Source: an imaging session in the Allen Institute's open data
# One familiar picture lifts most inhibitory cells: layers 1 to 3 of visual cortex in a trained mouse

A mouse watched eight familiar photographs for an hour. In one patch of its primary visual cortex, 63% of the inhibitory neurons were most active during the same photograph, where an even split would give about 13%. Yet that picture's single flashes evoked some of the smallest responses. Its effect built up over a few seconds, lasted through the gaps between flashes, and partly resembled what the cells did when there was no picture at all.

One reading is that the flashing images hold a large, mostly superficial group of inhibitory cells down, and that one picture does so less well, although several results resist this. The population also doubled its response when the picture changed, and fell quiet when the mouse stopped to drink.

## The circuit and the experiment

Cortical inhibitory neurons fall into a few families. Parvalbumin (PV) cells inhibit the bodies of excitatory neurons, and somatostatin (SST) cells inhibit their dendrites. VIP cells and SST cells inhibit each other. Layer 1 holds further types, including NDNF cells, which give prolonged inhibition to the outermost dendrites (Abs et al., 2018, Neuron). Because these families also act on one another, a stimulus that excites some inhibitory cells can quiet others.

In this male mouse, nearly six months old, the calcium indicator jGCaMP8s was targeted to all inhibitory families. The session does not say which cell belongs to which, so every family name below is a guess. Eight planes, from 34 to 304 µm deep, were imaged about 11 times a second. Of 511 cell bodies, 394 stayed stably in view and are described here. Activity is given as the percentage rise in fluorescence over a cell's baseline (ΔF/F), and differences as percentage points.

The mouse was at a late stage of training in change detection. An image appeared for 0.25 s every 0.75 s, with grey in between, and repeated for typically ten seconds. Licking when the image changed earned water. No flashes were omitted. Five minutes of grey screen came before and after the task, and a 30 s film shown ten times ended the session.

For the first 41 minutes the mouse ran most of the time and worked, catching 80% of 169 changes and licking at 24% of 25 sham changes. Then it gave up, and caught one of 80 changes in the last 14 minutes. The same cells can therefore be compared in a working and an idle animal.

## 1. One picture gradually lifts most of the population

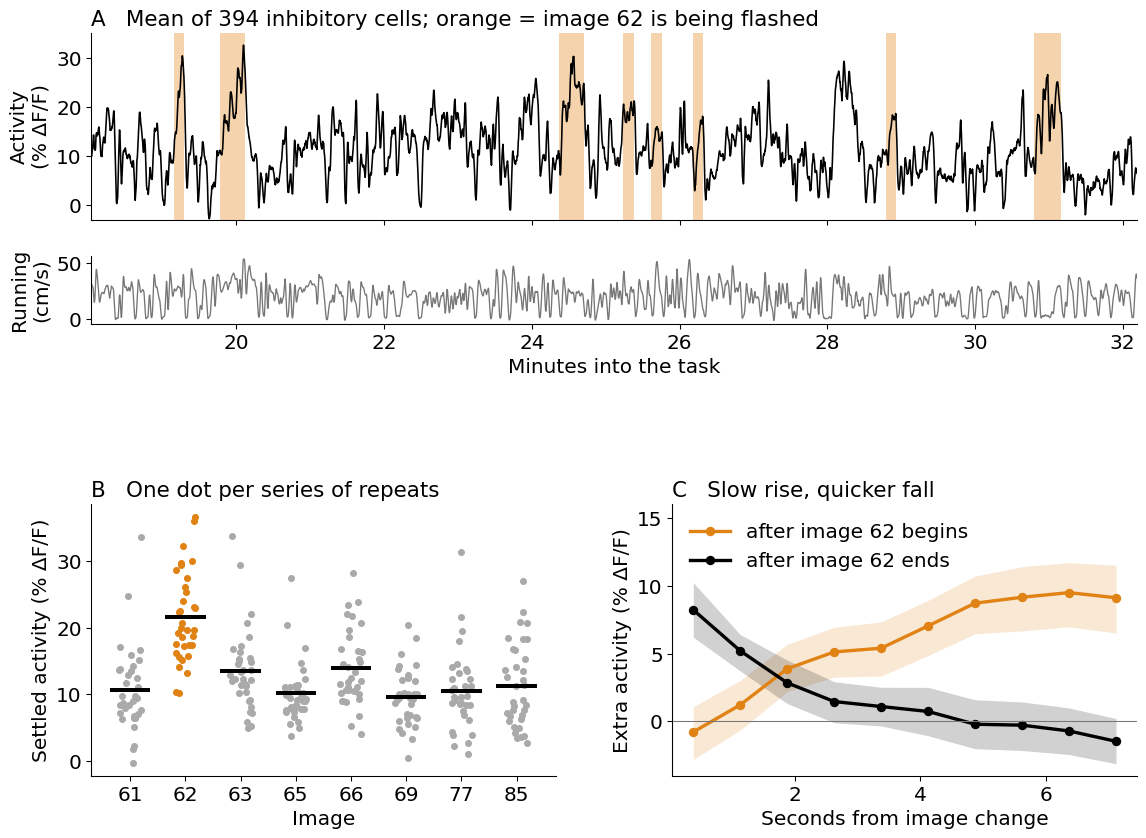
The picture is number 62 in the Allen Institute's set. From the seventh flash of a series onward, mean activity was 21.6% during image 62 and between 9.6% and 14.0% during the other seven. With running and slow trends allowed for, it raised 284 cells (72%) and lowered 43 (11%). No other image raised more than 102. None of 2,000 shuffles of the image labels produced even half the mean effect, although equally large surges came during 5% of other series.

The first flash of image 62 gave no extra fluorescence. The excess reached half its final size after 2.5 s (95% interval 1.6 to 4.0 s) and levelled off at about five seconds. When another image took over, it halved in 1.2 s (0.7 to 1.8 s). Once established, it was fully present at the end of each grey gap, 21% against 10%. It reached 82% of cells in the four upper planes, but only 36% at 304 µm.

Running and reward do not explain it. At matched speeds near 25 cm/s, activity was 23% against 12%. The difference survived in the motionless mouse, 11% against 5%, although only seven series of image 62 contribute there. It was the same whether or not the picture's arrival had been rewarded, and it was 10 points in both the first and the last 20 minutes. In the raised cells it was typically 3.6 times larger in the cell body than in the surrounding mesh of axons and dendrites, the neuropil.

Lingering calcium probably supplies part of the slowness. In firing estimated from the fluorescence, a third of the excess was present on the first flash and half by about 1.2 s, and it vanished as soon as the image changed. It still took about three seconds to reach full size. Some interneurons are known to gain activity gradually during a sustained stimulus (Heintz et al., 2022, Nature Communications). Here the gain may be a recovery from suppression.

## 2. Two groups of cells take turns, at different depths

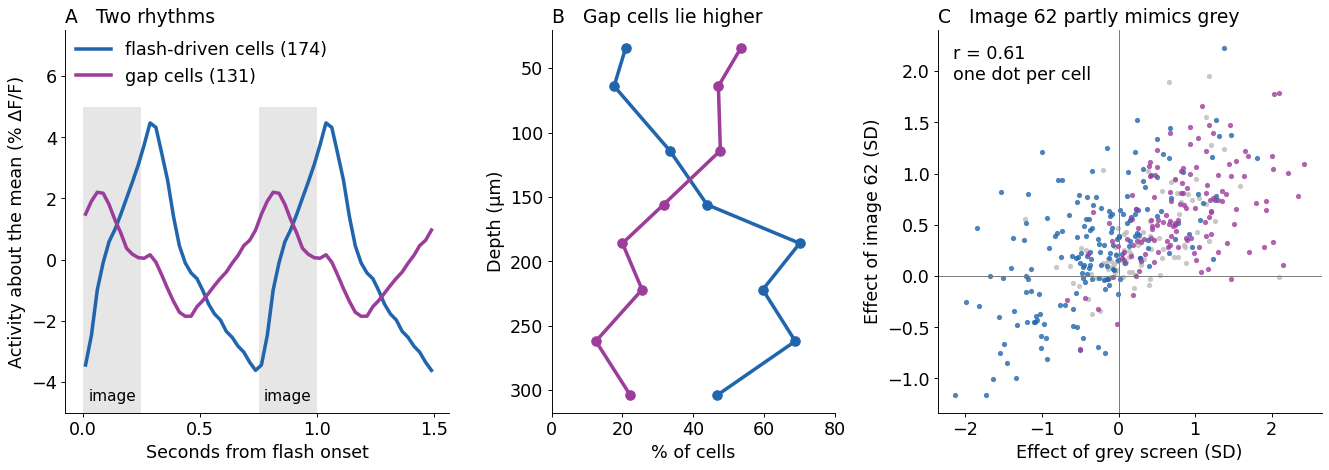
Within each cycle, 174 cells (44%) were flash-driven: they rose during the image by more than their surroundings did, and peaked at about 0.29 s. Another 131 (33%), called gap cells here, climbed during the grey interval. They peaked about 0.09 s into the next image, then fell to a low at 0.44 s. The remaining 89 met neither definition, and the groups are two ends of a continuous range. Of the 237 cells that could be classed in both halves of the task, 95% kept their class.

From 34 to 114 µm, 49% of cells were gap cells and 25% were flash-driven. From 186 to 304 µm the shares were 20% and 61%. The flash-driven cells also had a repeatable order. They reached half their peak between 0.06 and 0.20 s (the middle 80% of cells), and their ranks agreed across separate trials with a correlation of 0.77. The deepest came first, at 0.08 s, as excitation arriving from layer 4 would predict, but depth explained little of the order (rank correlation −0.19).

The climb in the gap looks like anticipation, and the working mouse did anticipate. Its speed swung by about 10 cm/s with every cycle, slowing before and during each image. After it gave up, the swing fell below 2 cm/s. The gap cells kept climbing all the same, by 2.5 points per gap during work, 2.0 during idle running and 1.5 at rest. Their rhythm needs neither the movement nor the job.

VIP cells are known to ramp between familiar images in this task and to be suppressed when the image arrives (Garrett et al., 2020, eLife). Cells of the Sncg family are also suppressed by visual stimuli (Bugeon et al., 2022, Nature). Both are candidates for the gap cells, with PV and SST cells the likely flash-driven ones. But gap cells made up 53% of the shallowest plane, in layer 1, where VIP cells are a minority. The pattern probably extends to layer 1's own types. The simplest mechanism is that each flash inhibits these cells and they then recover. Without omitted flashes, recovery cannot be cleanly told from prediction.

## 3. The odd picture acts partly like a blank screen

Gap cells were far more active with no images at all. In the running mouse they averaged 46% on the grey screen before the task and 17% during the early flashes. They averaged 24% during the late flashes and 48% on the grey screen afterwards. In all, 92% of them were more active on grey. When the flashes ended, a single event, they rose from about 7% to 50% within roughly two seconds. Their ripple in each cycle thus rides on a standing suppression.

Image 62 took gap cells from 15% to 33%, about halfway to their grey-screen level. Cell by cell, its effect resembled that of the grey screen, with a correlation of 0.61 (panel C above). The other images gave between −0.31 and 0.21. The resemblance to the effect of running was only 0.19. But image 62 matched the population's spontaneous surges (0.55) about as well as it matched grey, and allowing for these reduced the likeness to grey to 0.41.

Image 62 was also, narrowly, the weakest flash. It raised flash-driven cells by 3.7 points, against 4.6 to 7.2 for the other pictures. Of the 43 cells that it lowered, 36 were flash-driven, 32 lay at 186 µm or deeper, and all were also quieter on the grey screen. They fell on the very first flash of image 62, by 8 points.

My guess is that these are SST cells, or others that need strong visual input, and that they normally keep the gap cells down. Image 62 may hold little contrast in the part of the screen that this patch sees. The suppressors would then drop out and release their targets. This would fit the finding that VIP cells prefer low contrast and SST cells high contrast (Millman et al., 2020, eLife). The pictures themselves were not available to check.

Several results resist this account. Gap cells still dipped after each flash of image 62, by 3.2 points against 3.0 to 4.8 for the others. Across all eight images, the size of the flash response did not predict the gap cells' level (rank correlation −0.05), and three almost equally weak images caused no comparable build-up. Image 62 raised 106 flash-driven cells, although that group on average fell on grey. During repeats of one image, the supposed suppressors and the gap cells did not fluctuate in opposition (correlation 0.02). The film, hardly a weak stimulus, left gap cells high, at 37%. The suppression may be particular to familiar, repeated flashes.

The mouse also treated image 62 somewhat like a faint stimulus. While working, it caught 10 of 21 changes to that picture and 20 of 21 changes away from it. But it did even worse with changes to image 77, catching 7 of 21, and that picture caused no build-up. It caught 93% of changes to the other six.

## 4. Preferences are broad, but they last

The flash response depended on the image in 71% of flash-driven cells and 40% of gap cells. Tuning was broad: a typical flash-driven cell gave more than half its best response to five or six of the eight pictures.

A flash-driven cell's profile over the eight images in the first 20 minutes matched its profile in the last 20 with a median correlation of 0.60. Interleaved trials, which set the ceiling, gave 0.65, and different cells gave 0.25. The single best image stayed the same in only 28% of these cells, but interleaved trials did no better, at 30%. Near ties and noise, more than drift, explain the switching. Gap cells were less steady, at 0.31 against a ceiling of 0.49.

Together the cells were precise. Their activity during one repeated flash identified the image 99% of the time in held-out series, and 98% at the end of the grey gap. Both figures draw on calcium accumulated over earlier repeats; the rise evoked by one repeat alone gave 55%. A readout learned in the first 20 minutes was still 79% correct in the last 20, after the mouse had lost interest. Broad but distinct preferences are what one would expect if each cell pools a different, fixed sample of nearby excitatory neurons.

## 5. A change doubles the response, and registers even when the mouse misses it

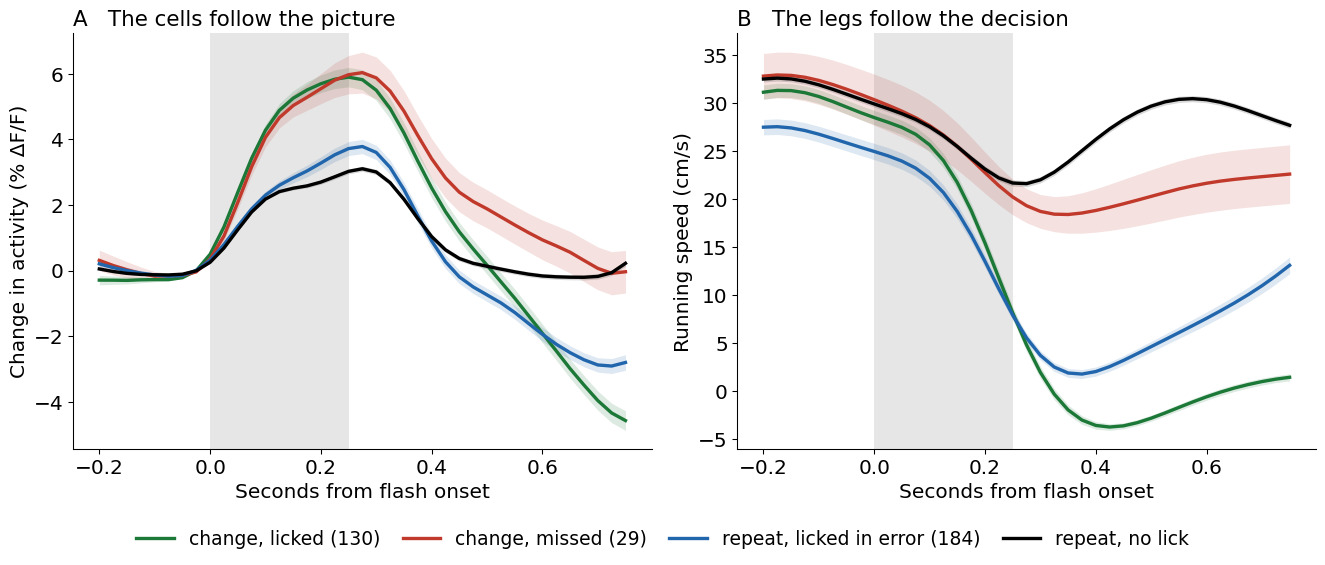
In the working, running mouse, a repeated image raised mean activity by 2.8 points. The same image arriving as a change added another 2.8. The extra response was reliable in 200 cells, and only 11 showed the reverse. Gap cells, which gave no net response to a repeat, gained 2.5 points. The change signal reached half its size at about 0.08 s. The mouse's extra braking reached half its size at 0.29 s, and the median lick came at 0.56 s.

Errors separate the picture from the action. The extra response was 2.8 ± 0.3 points on hits and 2.4 ± 0.5 on misses (mean ± standard error). Nine of these 29 misses drew a late lick; the other 20 gave 2.0 ± 0.6. When the mouse braked and licked at an unchanged image, it was only 0.5 ± 0.2. The cells identified the new image on 88% of misses and 86% of hits. Missed changes therefore reach this patch. Their pattern across cells was only about two-thirds as change-like, however, a difference that was borderline once picture and time were allowed for, so a weaker visual signal may contribute to misses.

The extra response faded while the mouse was still working, from 4.6 points in the first ten minutes to 2.4 over the next thirty. After it gave up, the figure was 1.6 ± 0.4 during running and 0.6 ± 0.4 at rest, so time in the session could explain the decline as well as lost engagement. The response to repeats during running was still 2.7. The probable source of the change signal is a fresh set of excitatory inputs that repetition has not yet weakened.

## 6. Collecting a reward quiets nearly every cell

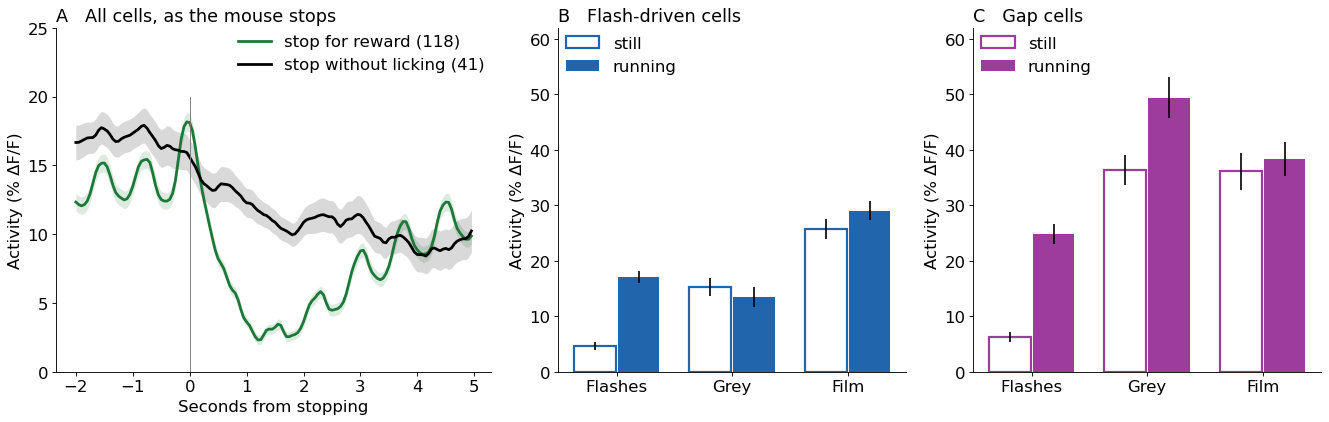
About two seconds after a detected change, mean activity had dropped from 13.9% to 3.1%. It fell reliably in 361 cells (92%) and rose in seven. Recovery took about four more seconds, as the mouse resumed running. After a missed change, activity stayed near 12%.

The mouse stops to drink, and stopping accounts for part of this. Within 1.5 s, stops without licking lowered activity by 5.1 points and stops for reward by 10.3, although the former began from higher speeds. The two kinds of stop affected similar cells (correlation 0.67). Most stops without licking came late in the session, however, so the remainder cannot be assigned with confidence to reward.

The scarcity of excited cells is surprising. Early in the learning of an auditory task, reward activates most VIP cells across the cortex, including visual cortex (Szadai et al., 2022, eLife). This population must contain VIP cells, yet only about 2% of its members were raised while the mouse drank, or 9% with the neuropil's fall subtracted in full. A well-predicted reward may no longer recruit them, or a brief burst may be buried in the fall. The fall itself probably reflects withdrawal of the excitation and neuromodulation that accompany running.

## 7. Running matters most while the images flash

During the late flashes, when the mouse alternated freely between rest and running, mean activity was 4.6% at rest and 17.8% in motion. Fully 88% of cells were higher during running. That gain of 13 points (95% interval 11 to 15) shrank to 4 points (2 to 6) on the grey screen and 5 points (1 to 11) during the film. It was 2 without the film's first showing, when the mouse ran almost throughout and activity surged to 47%. Running speeds were similar in all three settings, about 40 cm/s.

The difference lay mainly in the resting level (panels B and C above, which omit that first showing). In the resting mouse, gap cells sat at 6% under flashes and at 36% on both grey and film. Flash-driven cells gained 12 points from running under flashes and nothing on grey. Gap cells gained in both, 18 points and 13, although about half of the latter reflects a slow decline across the grey period.

The effect of locomotion on interneurons is known to depend on visual context: in darkness SST cells largely lose it, while most VIP and PV cells keep it (Pakan et al., 2016, eLife). The two groups here may differ in a similar way. Running did not cancel the gap cells' suppression, since it left them 24 points below their grey-screen level. Arousal is a serious rival explanation for the high resting levels. The end of the flashes and the start of the film may have kept the mouse alert even while it sat still.

## How far this reaches

These results come from one patch of cortex in one mouse, with no record of the pupil or of eye movements. Arousal or gaze tied to a particular picture could contribute to the effect of image 62. Calcium is an indirect measure of firing that favours slow changes over fast ones, and responses began so promptly that absolute latencies may read a few tens of milliseconds early. The tissue drifted by 2 to 7 µm in depth, which weakens comparisons of early with late activity but cannot explain differences between interleaved images.

The proposed circuit makes a testable prediction. If the odd picture is simply weak at this spot in the visual field, a distant patch of cortex should have a different odd picture. Lowering the local contrast of any familiar image should then release the same superficial cells, over the same few seconds.

